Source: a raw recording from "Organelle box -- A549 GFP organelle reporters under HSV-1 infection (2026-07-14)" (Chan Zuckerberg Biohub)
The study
Live A549 human lung adenocarcinoma cells, each well carrying one GFP-tagged organelle marker, are filmed uninfected or infected with mCherry-tagged herpes simplex virus 1 (HSV-1) at MOI 3, on a spinning-disk confocal.

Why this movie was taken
It is one field of an infected well (C2), one of 32 infected fields with this marker; 18 uninfected fields (wells A2, B2) are the controls. It was not chosen for what it shows and may be uneventful. Top left: GFP marker, labelled EDC4 (P-bodies), but the name is doubtful: the pattern matches ATG101 (autophagosome formation sites) on other plates, so two lines may have been swapped. Top right: label-free phase, one plane. Bottom left: viral mCherry, which fills infected cells, one plane. Bottom right: Hoechst (DNA), one plane. GFP is a maximum projection that may not span the cells' whole depth. Seven frames, 3 h apart, 0 to 18 h after virus was added; 0.351 µm per pixel. Fluorescence has fixed contrast and gamma 0.7, and the brightest parts can saturate. Bleaching, drift and focus are uncorrected. Cells can move, divide or detach unseen between frames.

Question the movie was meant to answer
Do the GFP marker's pattern, cell shape, viral mCherry signal and nuclear DNA staining change over 18 h after virus is added, and if so when and in which cells?

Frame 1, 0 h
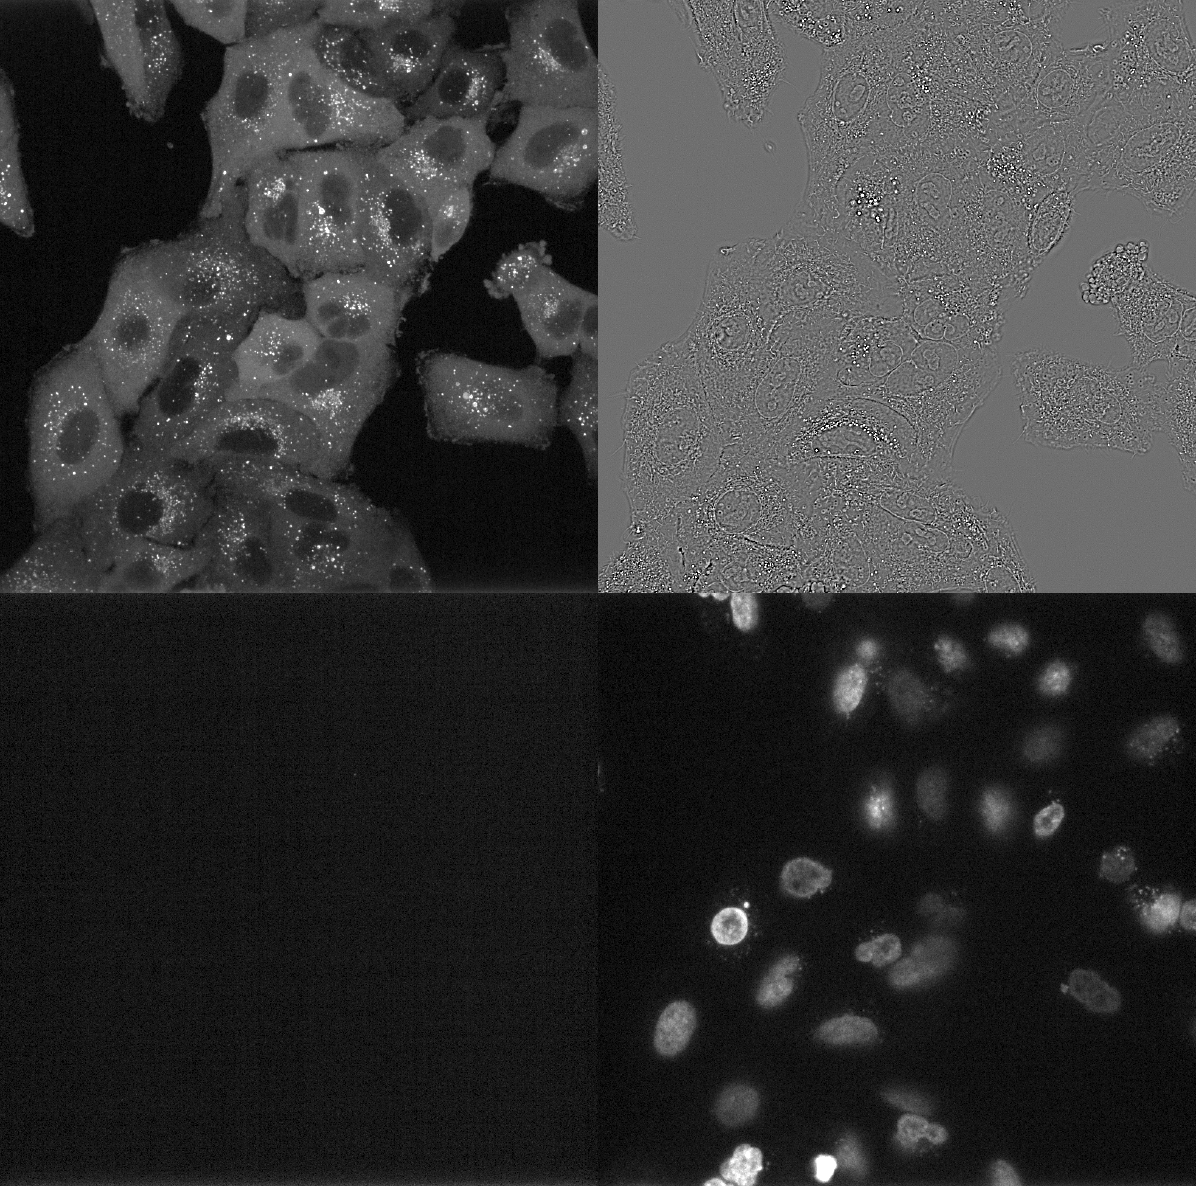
These A549 cells, a human lung epithelial line, have just met HSV-1 and still look like an uninfected culture. They spread flat in cohesive islands with a few separate neighbours, and no cell shows viral mCherry above background. That fits time zero: in other work, capsids must first travel to the nuclear pores and release DNA for transcription, so missing reporter cannot yet tell which cells are infected.

The GFP-tagged protein divides between a diffuse cytoplasmic pool, largely kept out of the nuclei, and many small puncta, often crowded beside the nucleus. P-bodies (EDC4) hold mRNA-decay proteins; ATG101 belongs to the ULK1 complex that starts autophagosomes. The dense juxtanuclear clusters seem more like membrane-associated sites than P-bodies, but don't settle the marker's identity. HSV-1 could disturb either system, since its vhs protein degrades mRNA and ICP34.5 restrains Beclin 1-dependent autophagy.

Most nuclei are oval with DNA throughout, without the emptied centres and marginated chromatin that replication compartments can later produce. The culture already varies: some nuclei are lobed, a few are small and very bright, perhaps condensed, and one cell at an island's edge carries a cluster of rounded blebs. Such features cannot be credited to the virus later.

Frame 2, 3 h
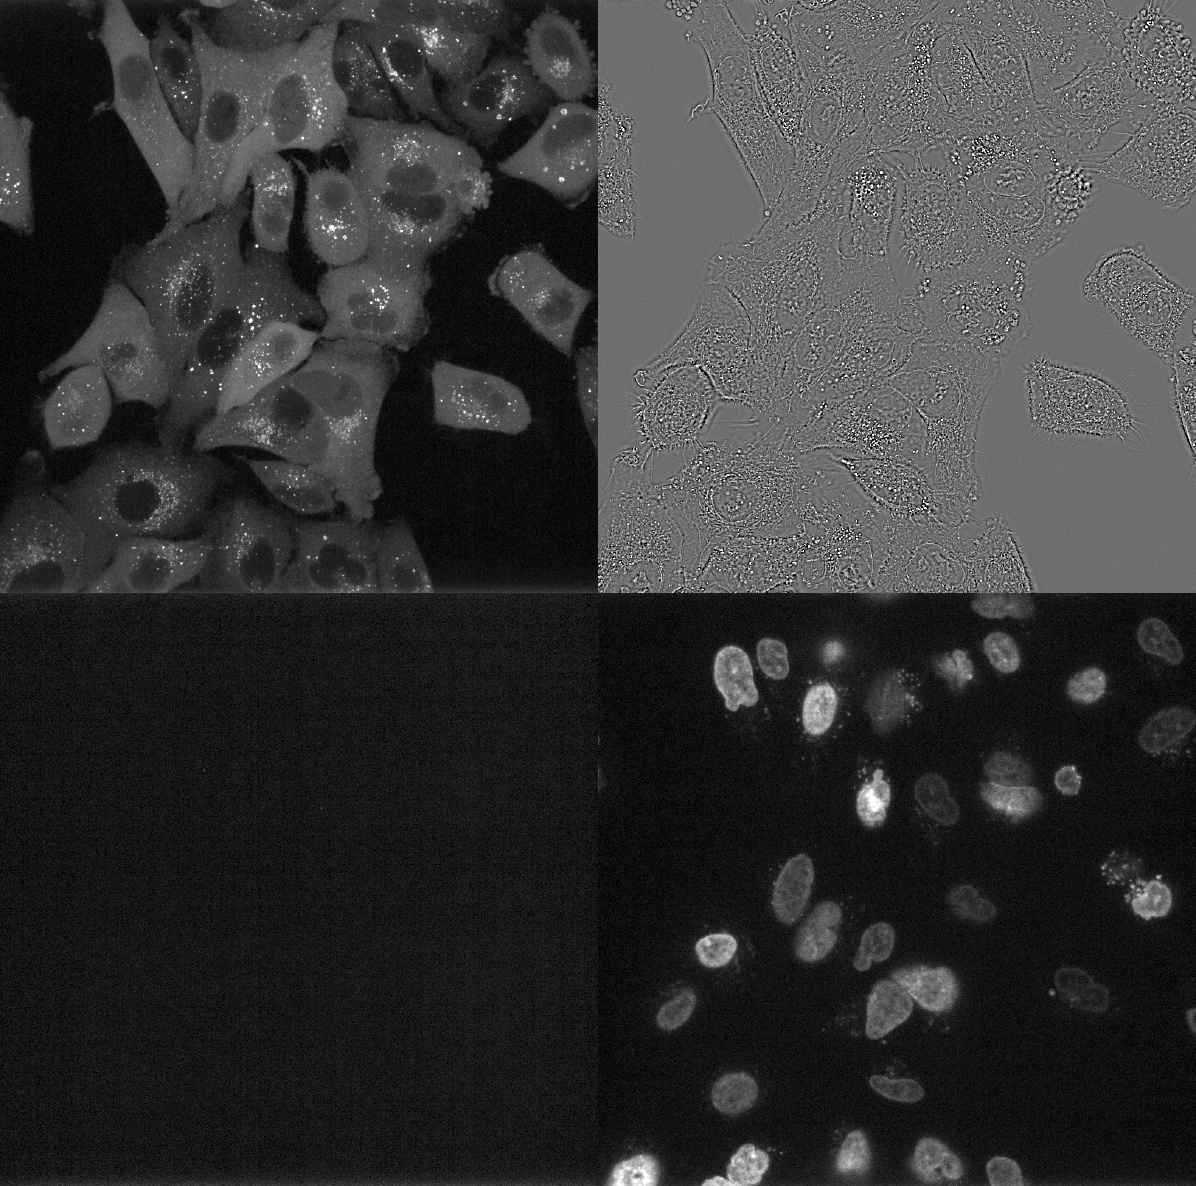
The cells are remodelling their edges and contacts, but none yet expresses detectable viral mCherry. At 3 h this doesn't rule out infection: in other work HSV-1 immediate-early genes are already active by now, and a reporter may lag, depending on its promoter and on fluorophore maturation.

Several cells have drawn in. The isolated cell beside the island now covers less area and trails fine retraction fibres from its ends, and gaps have opened between neighbours inside the island. Over the same 3 h the cells in three uninfected fields spread and gained ground, whereas here the covered area stays level (69 to 68%). Early infection, or something else in the inoculum, is therefore a likelier cause than ordinary motility. The blebs on the outlying cell have smoothed, so they were probably reversible. At the island's margin, a cell that already had a small nucleus has rounded and now blebs, perhaps dying.

The GFP-tagged protein still divides between cytoplasm and juxtanuclear puncta. Its nuclear shadow is slightly shallower, which thicker cells could produce in a projection. Nuclear rims look crisper, but focus changed, so this isn't evidence of chromatin margination.

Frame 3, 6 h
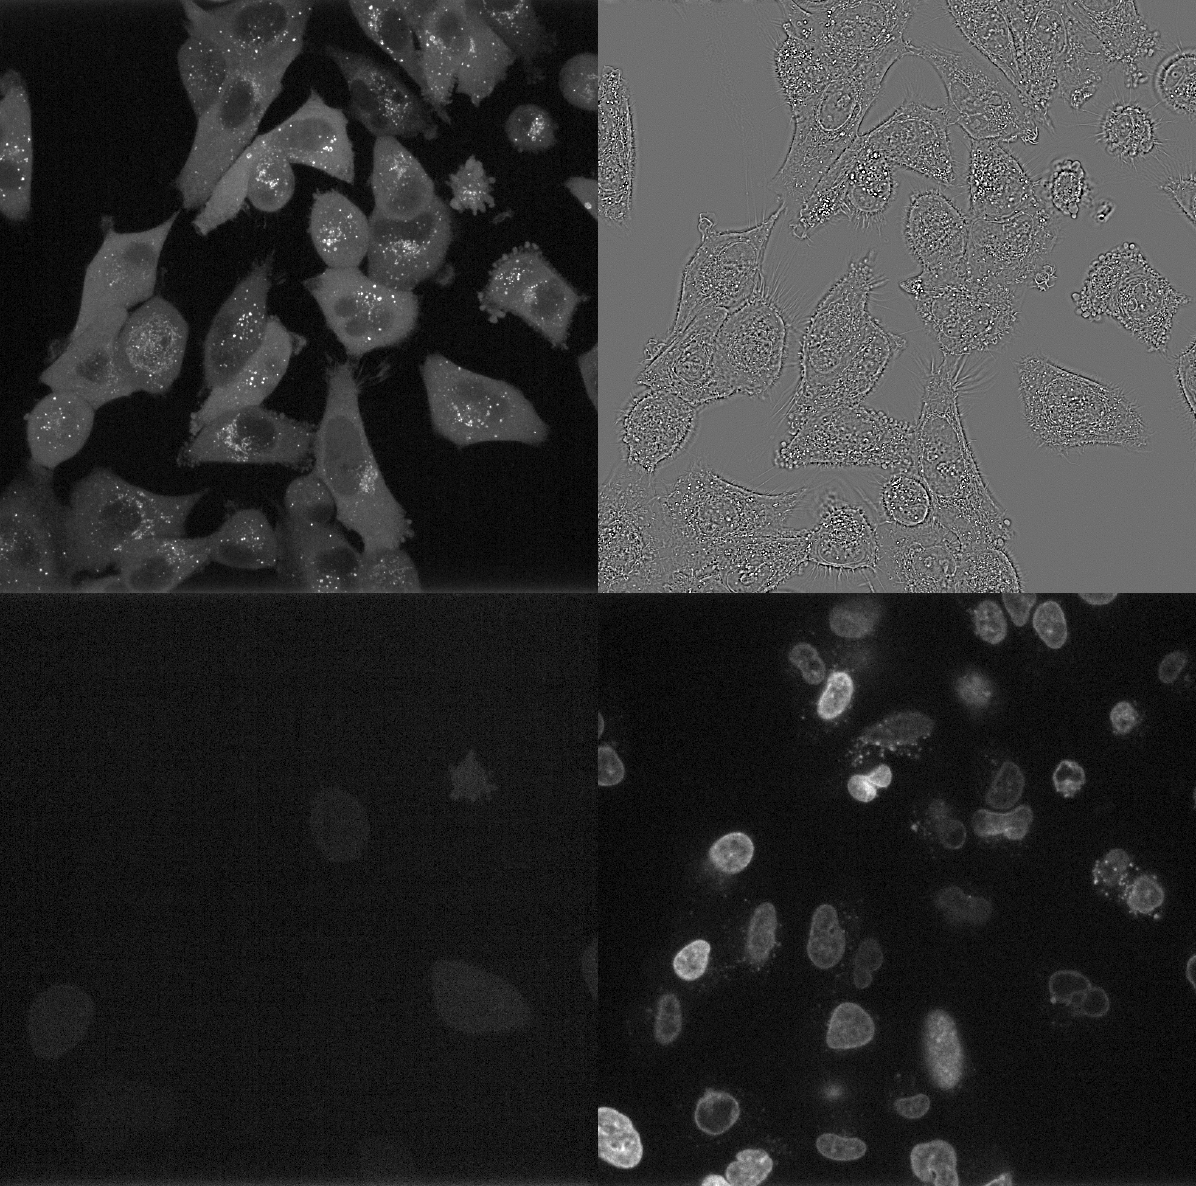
Viral gene expression has become detectable between 3 and 6 h: about seven cells now carry weak mCherry, including the isolated cell beside the island, an oval cell within it and a small cell at its far edge. Unlabelled neighbours may be uninfected or simply slower.

Some of these cells' nuclei are also changing. The isolated cell's lobed nucleus has swollen slightly and its DNA lies mostly at the rim, and a faintly positive cell's nucleus, filled at 3 h, now looks hollow. Growing replication compartments probably push host chromatin outward, as in other HSV-1-infected cells [PMC6832731], so the isolated cell's rim at 3 h, which I put down to focus, may have been an early sign.

The island has broken into smaller groups joined by retraction fibres, and covered area has dropped to 53% while uninfected fields keep spreading. Contraction thus belongs to the virus-treated culture, yet it runs ahead of the reporter: many contracting cells lack mCherry, while the positive isolated cell has re-spread. The blebbing marginal cell has shrunk to a spiky body with marginated, clumped DNA, and its mCherry is probably viral, since condensed dying cells in uninfected wells show none. The outlying cell blebs again. GFP puncta persist in positive cells, without a shared shift.

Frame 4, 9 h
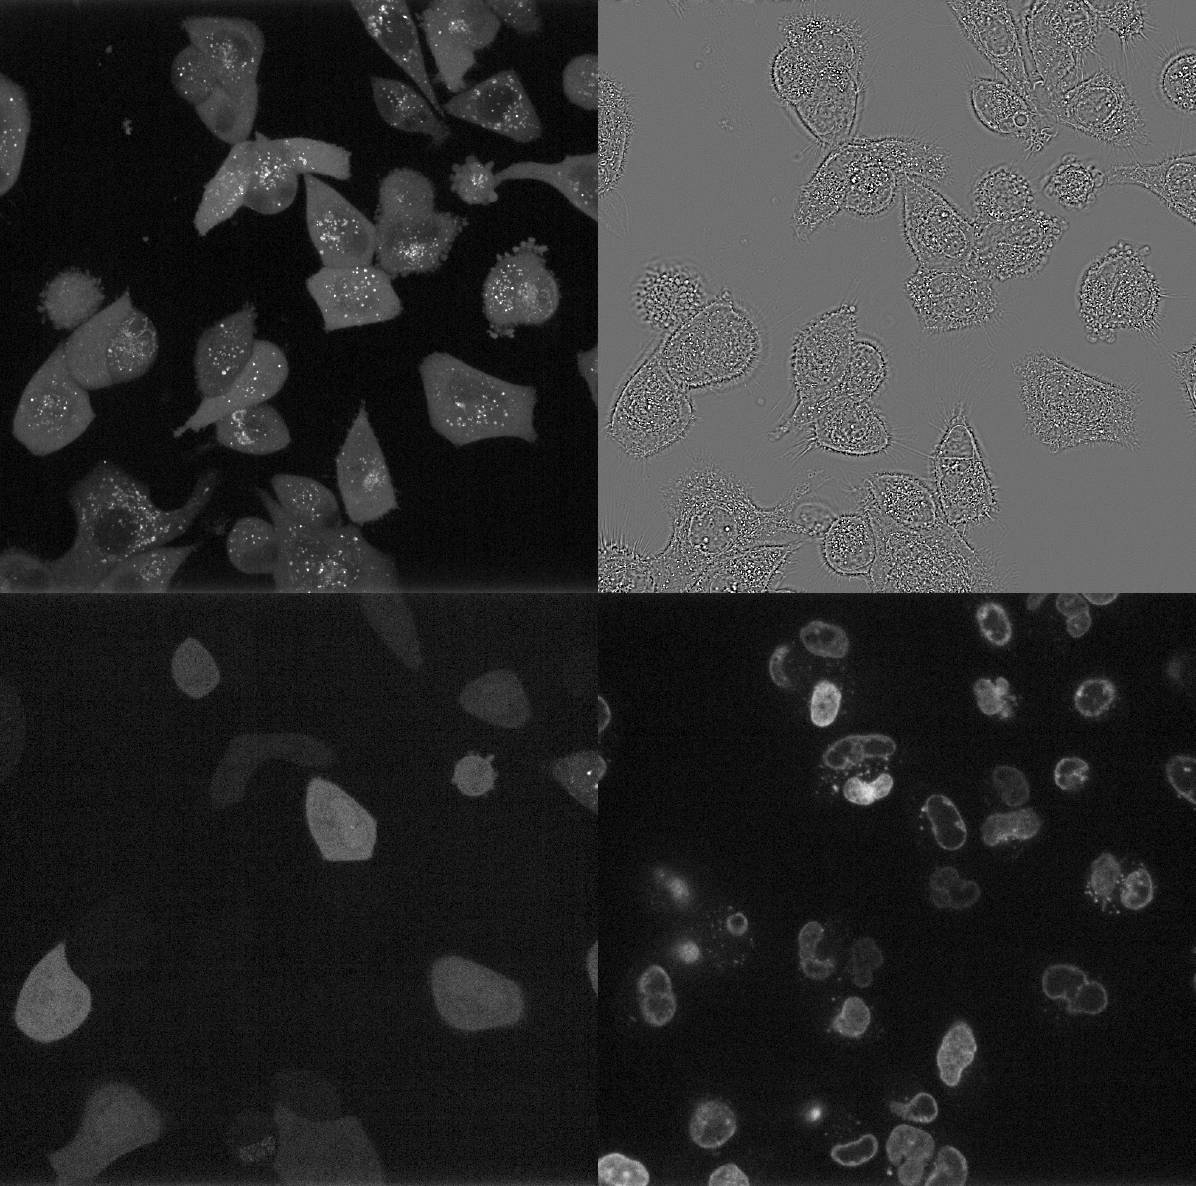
Viral gene expression has accelerated and spread: about fifteen cells now show clear mCherry and three more are at the limit of detection. The oval island cell and the far-edge cell have brightened more than the isolated cell, whose nucleus changed earlier, so infections are advancing at different rates, as single-cell imaging has shown elsewhere [PMC6570482].

Nuclear remodelling now tracks the reporter better. The oval cell's dim nucleus has become a clear DNA-rimmed oval, and the far-edge cell's nucleus has enlarged with its DNA at the rim, as expected if replication compartments fill the interior. Most clearly mCherry-negative nuclei in focus remain filled. One positive nucleus that looked hollow at 6 h now has internal texture, perhaps from focus.

The culture keeps contracting, to about 40% cover, but not cell by cell with the reporter: mCherry-negative cells draw in too, and one at the left has rounded and blebbed, its nucleus blurred as if lifting off. The spiky marginal cell still blebs but has brighter mCherry, so it is still expressing viral genes. GFP puncta spread out slightly in the oval cell, but its neighbour, without clear mCherry, also has scattered puncta, so no infection-specific redistribution of puncta is evident.

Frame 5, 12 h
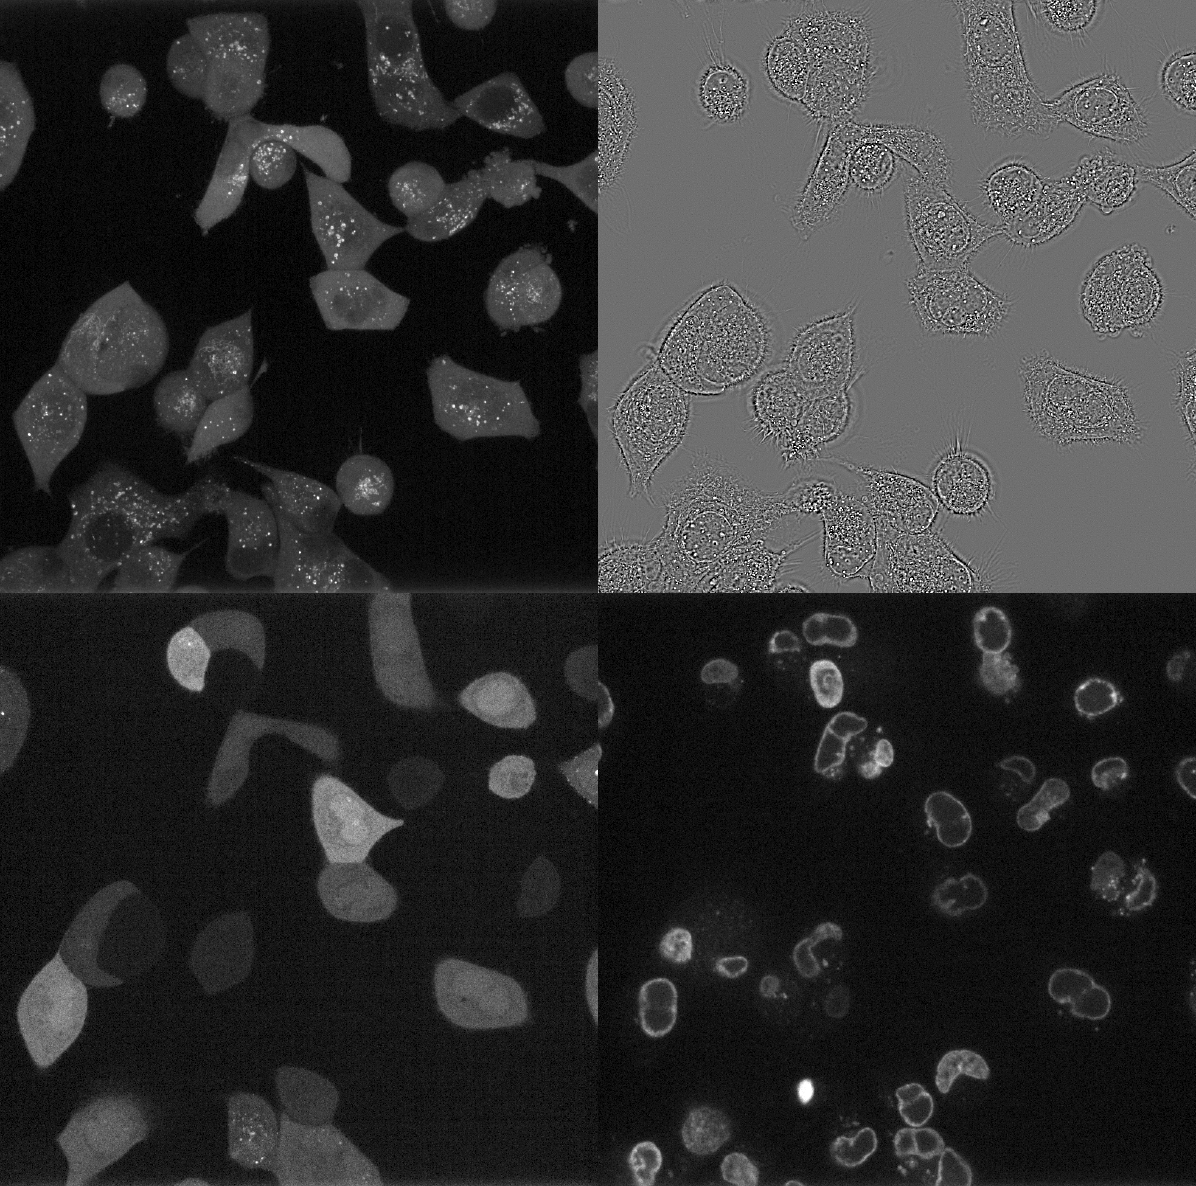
Infection has spread further through the monolayer: about twenty-five cells now show mCherry. The oval island cell and the far-left cell are among the brightest, while several new positives are still faint, which could reflect later entry or slower viral expression. The cell that blebbed at the left at 9 h is gone from its place, so it has probably detached.

Chromatin marginates close to reporter onset. The oval cell's lower neighbour has turned clearly positive as its dim, filled nucleus became a thin DNA rim, so it was probably already infected at 9 h and no fair comparison for GFP. In the upper cluster, a hollow-nucleus positive cell curves around a nearly negative cell whose nucleus stays filled. In the outlying pair that blebbed earlier, only one of two adjoining compartments is positive. One faint left-hand cell may still have a filled nucleus.

The GFP protein's puncta follow no common course: they look coarser in the oval cell but smaller and dimmer in its neighbour. Fine networks in a few cells, positive or negative, fit membranes better than P-bodies.

A negative spindle cell has rounded, whereas the isolated positive cell stays spread. A very compact DNA clump near the lower island, already condensed at 9 h, is probably a dead cell's remnant.

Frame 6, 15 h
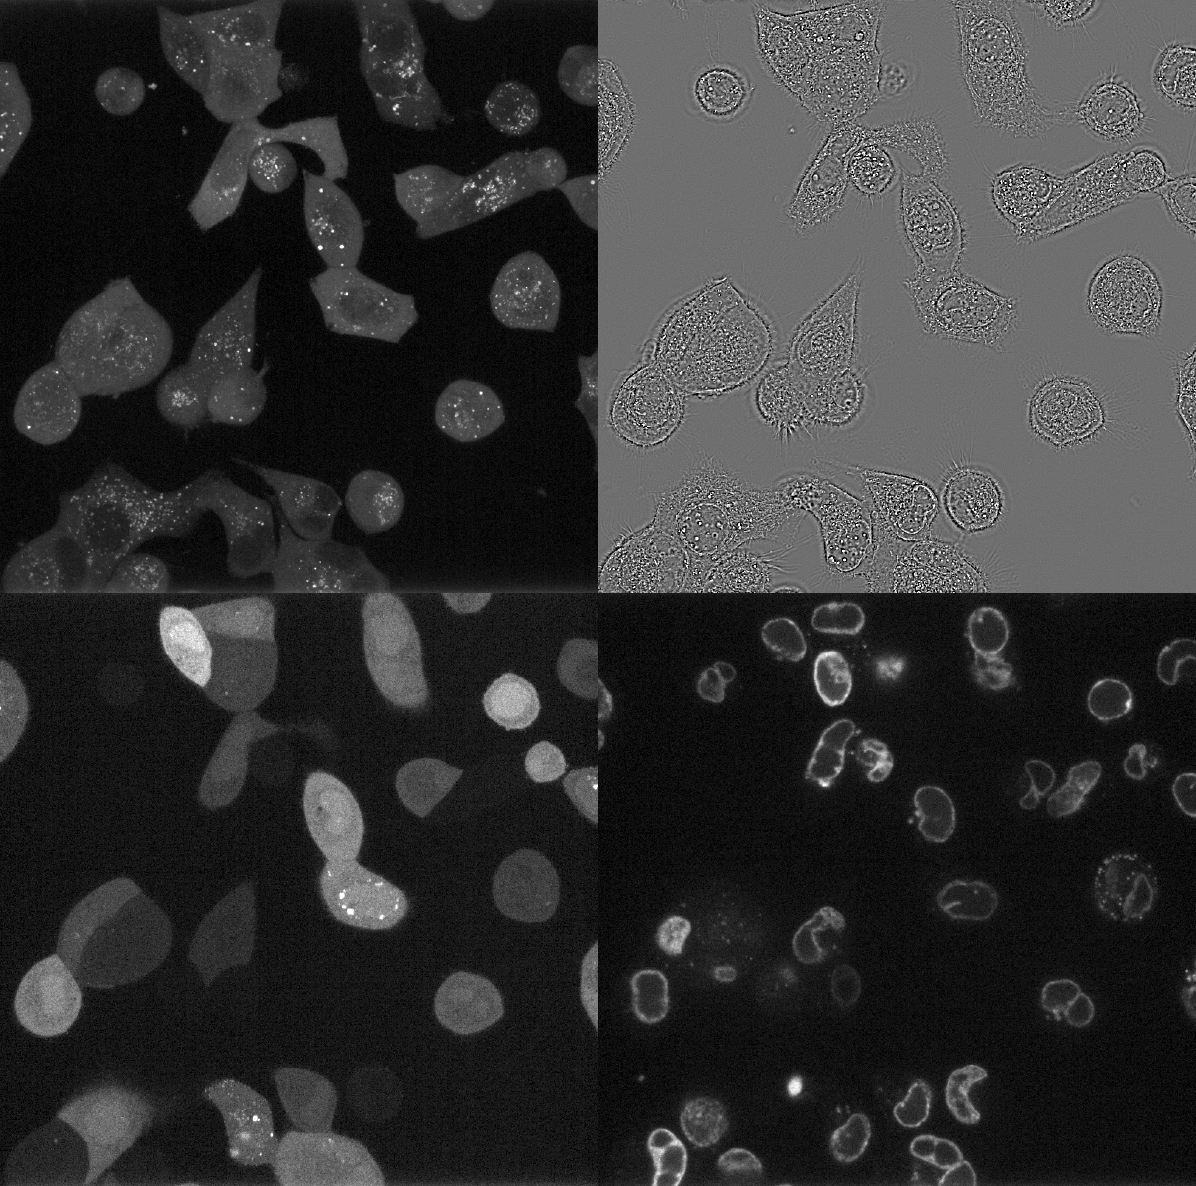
Infection now reaches nearly all cells in the field, and several advanced infections are losing their spread shape. The isolated positive cell, the bright far-left cell and a bright upper-right cell have rounded, and the oval island cell has withdrawn its side process. In other work, HSV-1 rounds cells by remodelling their cytoskeleton and adhesions. The link is still loose here: the brightest upper-cluster cell has lengthened, and weakly positive cells include round ones.

The outlying pair, with mCherry in only one compartment at 12 h, now has even mCherry throughout a single rounded outline that still holds two nuclei, and its GFP boundary is gone. Cell fusion is possible, though a cell sliding over its partner could look similar.

The upper cluster's nearly negative cell now has clear mCherry, and its filled nucleus shows a stronger DNA rim with patchy interior. It was probably a slower infection, not an uninfected comparison. The lower round cell repeats this pattern, with very faint mCherry and clearing in its crescent nucleus.

The oval cell's lower neighbour has gained bright mCherry bodies along its nuclear rim. They have no obvious GFP counterparts, so aggregates or lysosomes holding degradation-resistant mCherry are possible. GFP puncta still vary cell by cell, without a shared response.

